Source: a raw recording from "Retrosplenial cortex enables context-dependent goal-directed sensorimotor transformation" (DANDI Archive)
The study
Thirsty head-fixed mice lick for water after a brief whisker deflection, rewarded in only one of two background noises; licking after a tone is always rewarded. The authors study how context changes cortical activity from sensation to movement.

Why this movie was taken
One of many recordings, a calcium-insensitive control with blue laser. Awake mouse PB195, left dorsal cortex through the skull, widefield; marker tdTomato (line inferred; probably no ChR2). Changes reflect blood, movement or stray light, not calcium. One panel, dF/F, black -1.5% to white +6.7%, no haemodynamic or motion correction. Anterior right, lateral up, midline at bottom; the top right corner is outside the brain. Approximate atlas positions (x, y %): whisker S1 36,42; tongue/jaw M1 74,52; anterolateral motor 80,66; whisker M1/M2 70,81; retrosplenial 43,90. Pixels 27.8 µm, enlarged 2x; 0.1 s per frame (5 raw averaged). Four 5 s trials are joined, so the picture jumps every 5 s. Pink noise (whisker rewarded). Whisker at 1, 6 and 11 s, tone at 16 s; first licks ~1.8 and ~16.8 s, both with water. Laser 1-2 s at 49,74; 6-7 s at 16,74; 11-12 and 16-17 s just off the left edge.

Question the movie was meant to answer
Without a calcium sensor, does brightness change around stimuli, laser or licking, and if so where and when?

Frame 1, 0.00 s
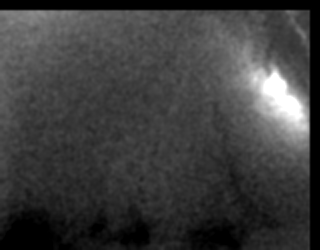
This is the left dorsal cortex of an awake, thirsty mouse, spanning retrosplenial, whisker sensory and frontal motor areas. Normally, a whisker deflection excites whisker S1, activity spreads to whisker motor cortex, and tongue/jaw and anterolateral motor areas help drive licking. This mouse carries tdTomato, which does not sense calcium, so spiking cannot brighten it directly. Neurons can still alter the signal through blood: in other cortical imaging, active tissue dilates its arterioles within about a second, and the added haemoglobin absorbs light, often dimming fluorescence. Brain movement and stray light add to this. The experiment asks how much such sources change around whisker, tone, laser and licking.

The mouse is now a second before the first whisker deflection, with the laser off. Most of the cortex sits near baseline, and neither S1 nor whisker motor cortex stands out. Patches along the midline are below −1.5%, probably where the sagittal sinus and its draining veins hold more blood or have shifted; a faint dark line through frontal cortex is probably another vessel. The anterolateral brain margin, beyond tongue/jaw M1, exceeds the display ceiling. Its position along the edge suggests movement or stray light rather than a cortical response, but one frame cannot separate these.

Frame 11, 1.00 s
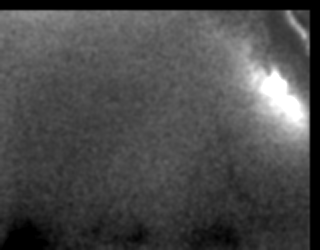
The cortex brightens slightly over the first half-second, by just under 1%, then levels off before the whisker stimulus. A small fall in blood volume, so that less haemoglobin absorbs the light, could explain it. However, the halo at the anterolateral margin widens over the same half-second, so brain movement probably contributes. The rise is diffuse across sensory and frontal areas. The midline patches shrink overall, with a brief re-darkening at 0.7 s, when the frontal dark line also returns. This shared fluctuation fits vessel pulsation or slight brain movement better than local neural activity. The core of the margin stays saturated, so nothing yet ties its excess to a recorded event.

At 1.0 s, as whisker deflection and laser begin, a thin strip outside the brain brightens abruptly. It has no cortical neurons, so this is probably scattered laser light, although stimulus-linked movement remains possible. Whisker S1 shows no distinct change, nor does the cortex at the laser target. Only the first moment of stimulation has been sampled, and an evoked blood response would normally come later.

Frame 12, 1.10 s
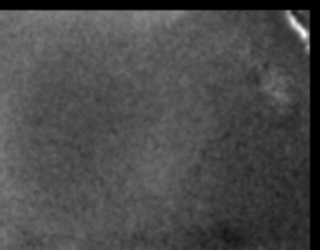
The anterolateral brain margin loses its excess within 0.1 s of whisker deflection and laser onset, leaving only a faint mottled remnant, while the dark midline patches largely fade. Paired changes at two distant edges, one dimming and one brightening, are too fast for vessel dilation or venous drainage. They fit best with the brain or head shifting, perhaps as the mouse reacts to the stimulus, though a change in stray light at the margin is possible. Added laser light alone could not remove brightness. The margin signal therefore does change around an event, and blood pooling is now a weaker explanation for the midline patches.

The strip outside the brain brightens further, supporting a non-neural source, probably scattered laser or movement. Cortex around the laser target is at most slightly brighter, plausibly scattered light; whisker S1 shows no focal change. One trial cannot separate whisker from laser effects.

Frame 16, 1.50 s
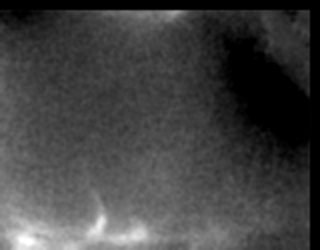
The mouse is probably beginning to move its body or jaw, shifting the brain under the skull about 0.3-0.5 s before the first registered lick. From 1.2 s, curved, vein-like structures near retrosplenial cortex brighten at the midline. The anterolateral margin then flips from faintly bright at 1.2 s to below −1.5% by 1.4 s, and this dark zone spreads toward tongue/jaw M1. The posterolateral corner of the cortex darkens as well, from about +2.7% to −1% by 1.5 s, while the lateral edge in between stays bright. Opposite changes at separate edges fit tissue displacement; in other mice, jaw movements such as licking and chewing are among the strongest drivers of brain movement (PMC12119086). Pressure-driven emptying of midline veins could add to it, but arteriole dilation would be too slow for the abrupt margin loss.

The strip outside the brain has faded by 1.4-1.5 s with the laser still on, so movement or changing stray light now explains it better than steady laser scatter alone, correcting my earlier preference. Whisker S1 shows no focal response, and the faint brightening around the laser target weakens. A dimming this close to jaw cortex could mimic suppressed activity in a calcium recording.

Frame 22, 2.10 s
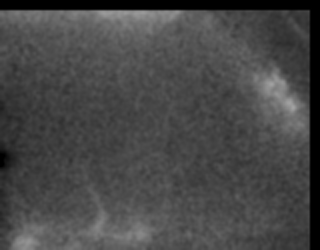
The brain probably shifts furthest around the first lick (~1.8 s), then swings back as the jaw and tongue complete that movement. The dark zone over tongue/jaw and anterolateral motor cortex is broadest at 1.7-1.8 s, shrinks at 1.9 s, vanishes by 2.0 s, and its outer margin is clearly above baseline at 2.1 s. The midline veins lose about a third of their brightness at 1.9 s and the dark posterolateral corner recovers by 2.0 s, so separate edges reverse together, supporting displacement. Arterioles would not be expected to reverse this fast, and the recovery starts before the laser ends at 2.0 s, so laser-off cannot have triggered it.

Veins near retrosplenial cortex stay faintly bright, perhaps because they still hold less blood or have not fully returned. A small dark spot at the posterior edge develops from about 1.8 s and persists, cause unknown. Whisker S1 shows no focal dimming about 1 s after deflection, so any evoked blood response is weak or hidden here. In a calcium recording, this sequence could pass for motor-cortex suppression followed by lick-related activation.

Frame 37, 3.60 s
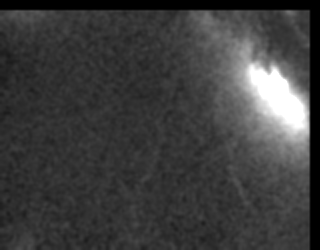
The cortex probably takes on some blood after the mouse reacts and starts drinking, since added haemoglobin absorbs more light. Sensory, retrosplenial and motor areas dim by roughly 1-2% between 2.1 and 2.6-2.8 s, then partly recover by 3.6 s. Whisker S1 does not stand out, so this looks more like a brain-wide arousal or movement response than a local whisker-evoked one. The drop is steepest at 2.4-2.6 s, just as the anterolateral margin loses its excess, so brain movement probably contributes.

The brain also keeps shifting, probably with continued licking or body movement. The margin loses its excess by 2.5 s while the midline veins remain bright, then climbs back from 2.7 s as those veins fade, and saturates broadly at 2.9 s. It weakens at 3.1 s and spreads most by 3.6 s, with a halo reaching tongue/jaw and anterolateral motor cortex. The laser is off throughout, so it cannot drive this. A thin frontal vessel turns from dark at 2.7 s to bright by 3.4 s, again fitting displacement. With a calcium sensor, the halo could pass for sustained lick-related activity.

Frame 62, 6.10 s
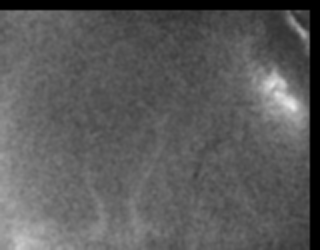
The cortex probably gives back some of the blood it took on around drinking, since less haemoglobin lets more tdTomato light through: central areas brighten from 3.6 s to about 4.5 s, by roughly 1%, then dim again to 4.9 s. The margin halo retreats from tongue/jaw and anterolateral motor cortex by 4.4 s, rebounds abruptly at 4.6 s and shrinks to a weak band by 4.9 s, so the brain has not simply settled. Two thin vessels, one central and one frontal, stand out most at 3.9-4.5 s, perhaps through narrowing or slight displacement. The lateral edge darkens at 4.2-4.4 s, and the posterior midline corner darkens at 4.4 s. Both recover by 4.6 s with the halo's rebound, but the lateral edge then darkens again.

A separate trial begins at 5.0 s. Its cortex brightens slightly before the stimulus, and the strip outside the brain is already bright by 5.7 s with the laser off, so laser scatter is not required. At 6.1 s, just after whisker and laser onset, the posterior edge is brighter; scattered light from the nearby laser may add to this earlier drift. Whisker S1 shows no focal response, though a blood response would come later.

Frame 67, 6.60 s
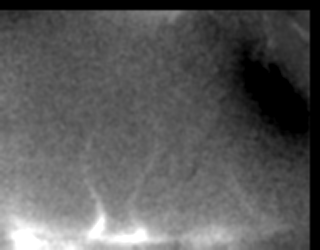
The brain probably shifts again about 0.3-0.6 s after whisker deflection, although no lick is registered in this trial. The anterolateral margin loses its excess by 6.3 s, regains some at 6.4 s, then plunges below −1.5% by 6.6 s, with the dark zone reaching toward tongue/jaw and anterolateral motor cortex. This nearly repeats the first trial, so I tied that swing too closely to licking: a startle, whisking, postural movement or unregistered jaw movement could do it.

The midline veins near retrosplenial cortex brighten steadily from 6.2 s and saturate by 6.6 s, even while the margin briefly rebounds. One rigid shift cannot easily explain both, so the veins may also be emptying, perhaps under pressure from body movement. The brightness spreads along the midline well beyond the laser target, and the strip outside the brain fades with the laser on, so scatter is not the main cause. Whisker S1 shows no focal change.

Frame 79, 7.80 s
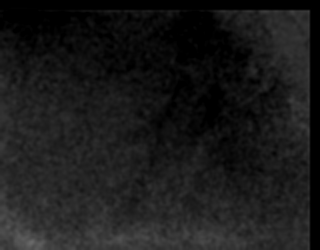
The brain probably stays displaced until about 7.7 s, then swings back abruptly, while the cortex may be taking on blood. The dark zone over tongue/jaw and anterolateral motor cortex expands from 6.8 to 7.2 s, is largest at 7.7 s, then largely breaks up by 7.8 s as the bright midline veins disappear. This abrupt joint change supports movement. The lateral edge, however, fades from about 7.2 s and the veins from about 7.4 s, while the margin is still dark. The veins also weaken briefly at 6.8 s, so these edges are not locked to one rigid shift.

Sensory and motor areas dim gradually after 7.0 s, then more steeply at 7.6-7.8 s, by roughly 2.5% in all. The slow part fits rising blood volume; the step is too fast and probably includes movement. The timing after the whisker resembles the first trial, but no lick is registered here, so I leaned too heavily on drinking; arousal or body movement suffices. Laser-off cannot directly explain the 7.8 s change, and whisker S1 shows no focal response.

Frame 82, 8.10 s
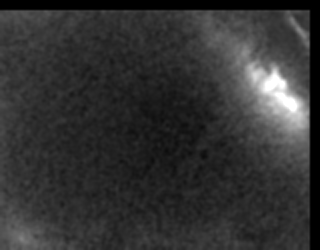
The brain probably swings past its resting position and on to the opposite side as the mouse finishes its movement. At 7.9 s the anterolateral margin turns bright while the posterior midline corner drops below −1.5%, the reverse of the pattern held until 7.7 s. Two vessels, one central and one frontal, are darkest in that frame and have mostly gone by 8.0 s. Dilation would not be expected to come and go that quickly, so displacement fits better.

The margin then keeps climbing and saturates by 8.1 s, its halo reaching anterolateral motor cortex, while the corner recovers to slightly bright. The two edges therefore stop opposing each other, so tilt, deformation or vein emptying may add to a simple shift. The strip outside the brain also brightens a second after laser-off, ruling out laser scatter here.

Only the far lateral edge regains its 7.8 s loss within 0.3 s, so the step there was mainly movement. Whisker S1 and central cortex recover little and stay about 0.4% below baseline, perhaps from added blood.

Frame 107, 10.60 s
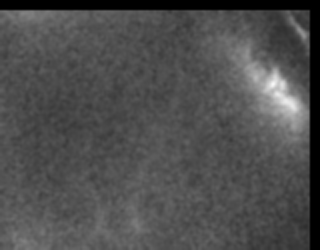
The cortex probably sheds blood late in the second trial. Sensory and motor areas stay dim to about 8.9 s, then brighten steadily to 9.8 s, as expected if less haemoglobin absorbs the light. Three thin vessels running to the midline, probably veins draining to the sagittal sinus, brighten alongside the midline itself and are clearest at 9.4-9.8 s. They lack obvious dark partners and develop over about a second, so narrowing or emptying now seems likelier than displacement alone. The central and frontal vessels brightened similarly about 3.0-3.5 s after the first whisker stimulus. The anterolateral margin peaks near 8.2 s, then shrinks but stays saturated.

A separate trial begins at 10.0 s. At 10.5 s the dark posterior midline corner turns bright and the strip outside the brain brightens; by 10.6 s the margin has lost much of its excess. This fits a brain shift before any whisker or laser onset. My earlier notes therefore tied such swings too closely to the stimulus: spontaneous movement or breathing can probably produce them.

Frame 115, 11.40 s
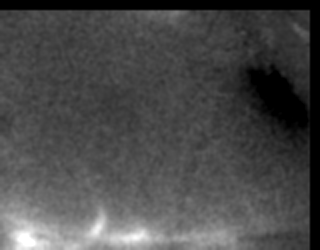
The mouse probably makes a quick, stereotyped movement after the whisker deflection, again with no registered lick. Before the stimulus, its brain swings one way: by 10.9 s the anterolateral margin saturates, the posterior midline corner drops below −1.5% and a frontal vessel shows dark, probably from spontaneous movement or breathing. The corner turns bright by 11.1 s while the margin is still saturated. The margin then loses its excess by 11.3 s and plunges below −1.5% by 11.4 s, as the midline veins saturate. The midline leads, so vein emptying or deformation may add to a simple shift.

The deep margin loss has now followed the whisker at about 0.3-0.6 s in all three trials, though the laser moved each time and now lies off the imaged area. My last note thus loosened the stimulus link too much: smaller swings are spontaneous, but this one is probably a startle or whisking response. Seeing the laser is a less likely cause, since in another recording of this mouse the laser without a stimulus left the margin steady. Whisker S1 shows no focal change.

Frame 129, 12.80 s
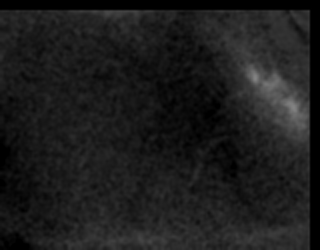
The mouse probably holds a second, larger displacement until an abrupt release 1.6-1.8 s after the whisker stimulus. The anterolateral margin nearly recovers at 11.6 s, then plunges further by 11.9 s, its dark zone spreading over tongue/jaw and anterolateral motor cortex until 12.6 s. By 12.8 s it is above baseline, and the bright midline and lateral edge have faded. Trial two released at similar timing; trial one, with a lick, reversed about 0.8 s earlier, so licking may shorten the posture. The laser stopped at 12.0 s, so it sustains neither the displacement nor its release.

The posterior of three vessels running to the midline is bright from 11.2 s. All three are brightest at about 11.8-12.1 s, as the dark zone grows again, consistent with veins being squeezed empty. A frontal vessel shows paired bright and dark sides at 11.6-11.7 s, marking displacement as well. The veins' near-loss by 12.8 s weakens my earlier slow-narrowing account; pressure and displacement probably both contribute. Sensory and medial motor cortex brighten until about 12.0 s, dim gradually, then drop steeply, suggesting blood changes followed by movement. Whisker S1 shows no focal response.

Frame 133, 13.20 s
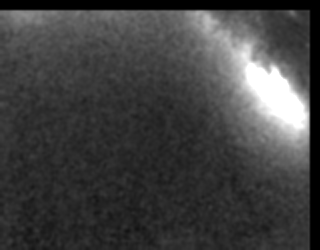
The brain probably overshoots its resting position as the mouse relaxes from its whisker-triggered posture, repeating the second trial's sequence at nearly the same delay. The anterolateral margin climbs from 12.8 s and jumps to broad saturation between 13.1 and 13.2 s, again without a registered lick and over a second after laser-off. Its notched streaks intensify in place, as a tiny shift or tilt of a steep tissue edge would produce. A central and a frontal vessel show dark around 12.9 s and are gone by 13.2 s, too brief for dilation. The posterior midline corner stays below −1.5% until 13.1 s, then recovers as the margin jumps, so the two edges stop opposing each other and deformation or a light change must contribute.

Within 0.4 s the lateral edge rises nearly 2% above baseline, but whisker S1 and central cortex only return to it, about 1% below where the steep drop began. Movement therefore explains the drop at the edge and part of it elsewhere; medial cortex stays slightly low, perhaps from retained blood. The halo over tongue/jaw M1 could mimic motor activation without licking. Whisker S1 shows no focal response.

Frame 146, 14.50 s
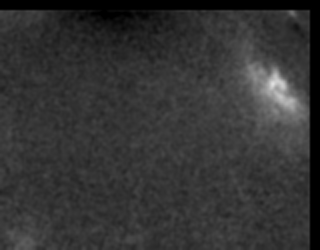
The brain probably holds its overshoot for about a second, rocking as it does so, then slides back towards rest, as the mouse likely ends the movement. The halo beside tongue/jaw and anterolateral motor cortex peaks at 13.5 s, shrinks at 13.7 s, is widest at 13.8 s and swells once more at 14.1 s. It then collapses, leaving weak, fixed streaks at the margin by 14.5 s. With no laser or registered lick, neither explains this sequence.

The posterior midline corner brightens at 13.8 s and is fading at 14.1 s, before the margin falls. The lateral edge starts to drop below −1.5% at 14.2 s and stays dark. This staggered order suggests tilt or deformation rather than one rigid shift. The first trial also lost its halo and lateral-edge brightness about 3.3 s after the whisker, whereas the second kept a saturated margin, so this late phase varies.

The cortex brightens broadly at 13.8 s, dims by 14.1 s and evens out by 14.5 s. Such quick swings probably include movement, weakening my retained-blood explanation for the low medial signal. Whisker S1 stays indistinct.

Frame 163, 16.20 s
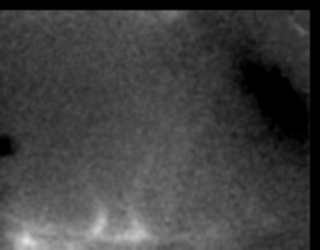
The mouse probably makes the same abrupt movement to the tone as to the whisker, so I tied this posture too closely to whisker deflection. Between 16.0 and 16.2 s the anterolateral margin flips from bright to below −1.5%, the dark zone reaches tongue/jaw and anterolateral motor cortex, and the midline veins turn from dim to bright. This comes within about 0.2 s of tone onset, earlier than the deepest loss after the whisker and some 0.6 s before the first registered lick. A startle or lick preparation could cause it; seeing the laser is less likely, since this laser site without a stimulus left the margin steady in another recording of this mouse. Scattered laser light cannot darken the margin, nor the small spot at the posterior edge, whose cause is unclear.

Sensory and motor cortex dimmed late in the third trial. In the separate fourth trial, from 15.0 s, they fade again before the tone, unlike the earlier pre-stimulus brightening, so slow baseline drift, perhaps blood volume, has no fixed direction. The brightening by 16.2 s is too prompt for evoked blood flow, and whisker S1 stays indistinct.

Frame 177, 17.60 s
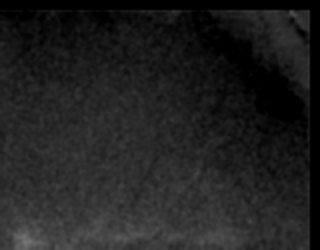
The brain probably reaches a large displacement just before the first registered lick (~16.8 s), then swings back as licking begins, as in the first trial. The dark zone over tongue/jaw and anterolateral motor cortex peaks around 16.7 s, is already shrinking at 16.9 s with the laser still on, and is gone by 17.0 s. Recovery close to the first lick in both rewarded trials supports licking, rather than laser-off, ending the posture.

By 17.3 s the margin plunges again with the laser off, probably through continued licking or body movement. The dark zone is as wide at 17.5 s as before and already shrinking at 17.6 s. The midline veins stay bright through the first recovery, then fade during this second plunge, so vein emptying or deformation must add to a rigid shift. A frontal vessel showing paired bright and dark sides at 17.4 s marks displacement directly.

Sensory and motor cortex dim broadly from 17.1 to 17.6 s, resembling the first trial's post-lick dimming; added blood and movement probably both contribute. In a calcium recording, this could pass for lick-related suppression.

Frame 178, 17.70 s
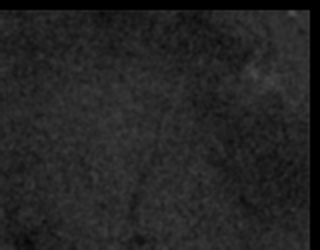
The brain probably completes its return from the second displacement, as the mouse ends one movement in its drinking bout. The dark zone over tongue/jaw and anterolateral motor cortex, already much smaller at 17.6 s, disappears, leaving two small spots just above baseline at the margin. Meanwhile the midline veins lose their last brightness, and the posterior midline corner turns dark. With the laser off since 17.0 s, neither laser light nor its offset explains this.

A central vessel, dark since about 17.4 s, and a frontal one now show dark, as they did when the posture released in trials two and three. The delay, 1.7 s after the tone, also matches those lick-free trials, so I gave licking too much credit for ending the posture; it may only interrupt it.

Lateral cortex regains part of its loss while medial cortex slips slightly, so the preceding lateral dimming was partly movement. The cortex still sits below baseline, most clearly in frontal areas, leaving room for added blood.

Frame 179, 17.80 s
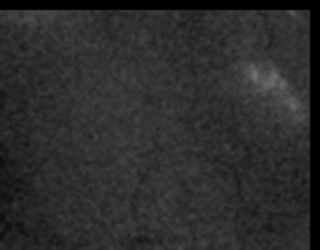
The brain probably carries on past its resting position as the mouse finishes this movement, as it did 1.8-1.9 s after the whisker in trials two and three. The two weak spots at the anterolateral margin grow into a streaked band reaching about 2% above baseline beside tongue/jaw and anterolateral motor cortex. The laser is off, and a central and a frontal vessel stay faintly dark, which still fits displacement.

Lateral and frontal cortex now lie near baseline, having regained most of their loss within about 0.3 s of its deepest point at 17.5 s. Vessels would not be expected to clear added blood that fast, so I left too much room for blood in the frontal dimming; much of it was probably movement. The posterior edge goes the other way, darkening in a broader strip beside retrosplenial cortex, which suggests tilt or a shift of the whole brain. With a calcium sensor, the bright margin during drinking could pass for lick-related motor activation. Whisker S1 stays indistinct.

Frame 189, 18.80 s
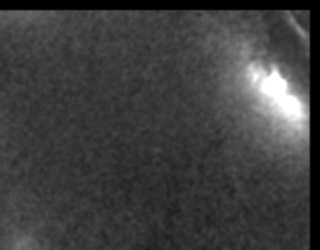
The brain probably rocks repeatedly during the drinking bout, on top of a slower overshoot. The anterolateral margin climbs to saturation by 18.1 s, weakens at 18.3 s, partly recovers, dips at 18.6 s, then saturates broadly at 18.8 s with a halo over tongue/jaw and anterolateral motor cortex. The posterior midline corner follows each swing, dark at 18.3 and 18.6 s and bright at 18.4-18.5 and 18.8 s, and the wider cortex follows faintly. Blood vessels could not reverse so often. Rhythmic licking or breathing could, but thirsty mice lick about every 0.1 s in other work (PMC3364982), too fast for 10 frames per second. Any single licks would be smeared or appear falsely slow.

The two edges now rise together, so opposite edges are not a general signature of movement here; vertical motion, pressure or a light change may contribute. I was too quick to say the movement was finishing at 17.8 s. The strip outside the brain brightens by 18.3 s and stays bright through the dips, with the laser off. Whisker S1 stays indistinct.

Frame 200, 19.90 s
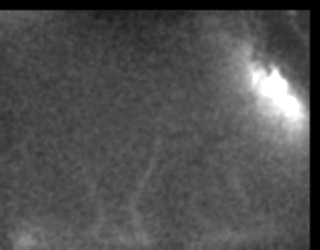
The cortex probably sheds blood late in the drinking bout, while the brain rocks once more and starts to settle. Sensory and motor areas brighten gradually from 19.0 to 19.9 s, by about 1%, as expected if less haemoglobin absorbs the light. A central vein running to the midline stands out from 19.4 s and persists, with fainter veins beside it by 19.9 s.

The anterolateral margin behaves differently: it dips at 18.9 s, saturates broadly by 19.2 s, peaks around 19.5 s and then shrinks, while veins and cortex stay bright. This separation supports a blood component beyond movement, so I discounted slow emptying too far in the third trial, although the vein's quick appearance allows some displacement. Similar vein brightening came about 3-4 s after the whisker in trials one and two but hardly in trial three, so drinking is not required and the effect is not constant.

The lateral edge darkens slightly from 19.6-19.7 s as the strip outside the brain fades, suggesting continued tilt. The laser is off, and whisker S1 stays indistinct.

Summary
The tdTomato in this cortex cannot report spiking, so its brightness follows blood absorption, brain movement and stray light. All four trials run through a similar sequence. The anterolateral margin starts bright (0.0 s), then falls below −1.5% about 0.3-0.6 s after each whisker deflection (1.4, 6.6, 11.4 s) and within 0.2 s of the tone (16.2 s), while the midline veins brighten. The dark zone reaches tongue/jaw and anterolateral motor cortex. It reverses by 2.0 s in the first trial, 7.8-7.9 s in the second and 12.8 s in the third; in the fourth it reverses by 17.0 s, returns at 17.3 s and is gone by 17.7 s. The margin then overshoots to saturation (2.9, 8.1, 13.2, 18.1 s). The brain probably shifts as the mouse startles, whisks or braces, then rebounds. Slower dimming across the cortex (2.1-2.8 s) and late brightening (8.9-9.8, 19.0-19.9 s) probably include changing blood volume. Whisker S1 shows no focal response in any trial.

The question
Partly. Brightness clearly changes without a calcium sensor, by more than the display range at the anterolateral margin, by several percent at the midline and by about 1.5-3% within a trial across central cortex. Compare 0.0 s with 16.2 s, and 12.0 s with 12.9 s. The large swings follow whisker and tone, including two trials without registered licks (6.6, 11.4 s), so registered licking is not required. Licking may shorten or repeat them (2.0, 17.0-18.8 s). No clear glow follows the laser target, and many changes occur with the laser off. Every trial here pairs laser with stimulus. However, in other recordings, four laser-only trials in three mice, two of them in this mouse, left the margin steady, so the laser alone is probably not enough. Four trials cannot separate whisker or tone from the movements they evoke, or blood from movement.

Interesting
1. The mouse may make one stereotyped movement to any salient cue. Swings resemble each other after whisker and tone, with release at 1.6-1.8 s in the two lick-free trials and again in the fourth. It is not obligatory: in another recording of this mouse, a whisker deflection with neither laser nor lick brought no plunge, and a similar plunge came with no recorded event. I am fairly confident of the pattern here, less of its cause. Face and body video with many cue-only and blank trials would test it.

2. Midline veins may be squeezed empty as the mouse braces. They brighten before the margin falls at 11.1 s and stay bright as it recovers at 17.0 s, so one rigid shift is not enough. My confidence is moderate. Image registration, haemoglobin-sensitive reflectance and abdominal muscle recording would separate emptying from displacement.

3. Cortical veins may lose blood 3-4 s after a cue. A central vein stands out at 3.9-4.5, 9.4-9.8 and 19.4-19.9 s, with or without licks, but hardly in the third trial (about 14-15 s), and displacement may contribute. My confidence is low. Two-photon measurement of vein diameter over many trials would test it.

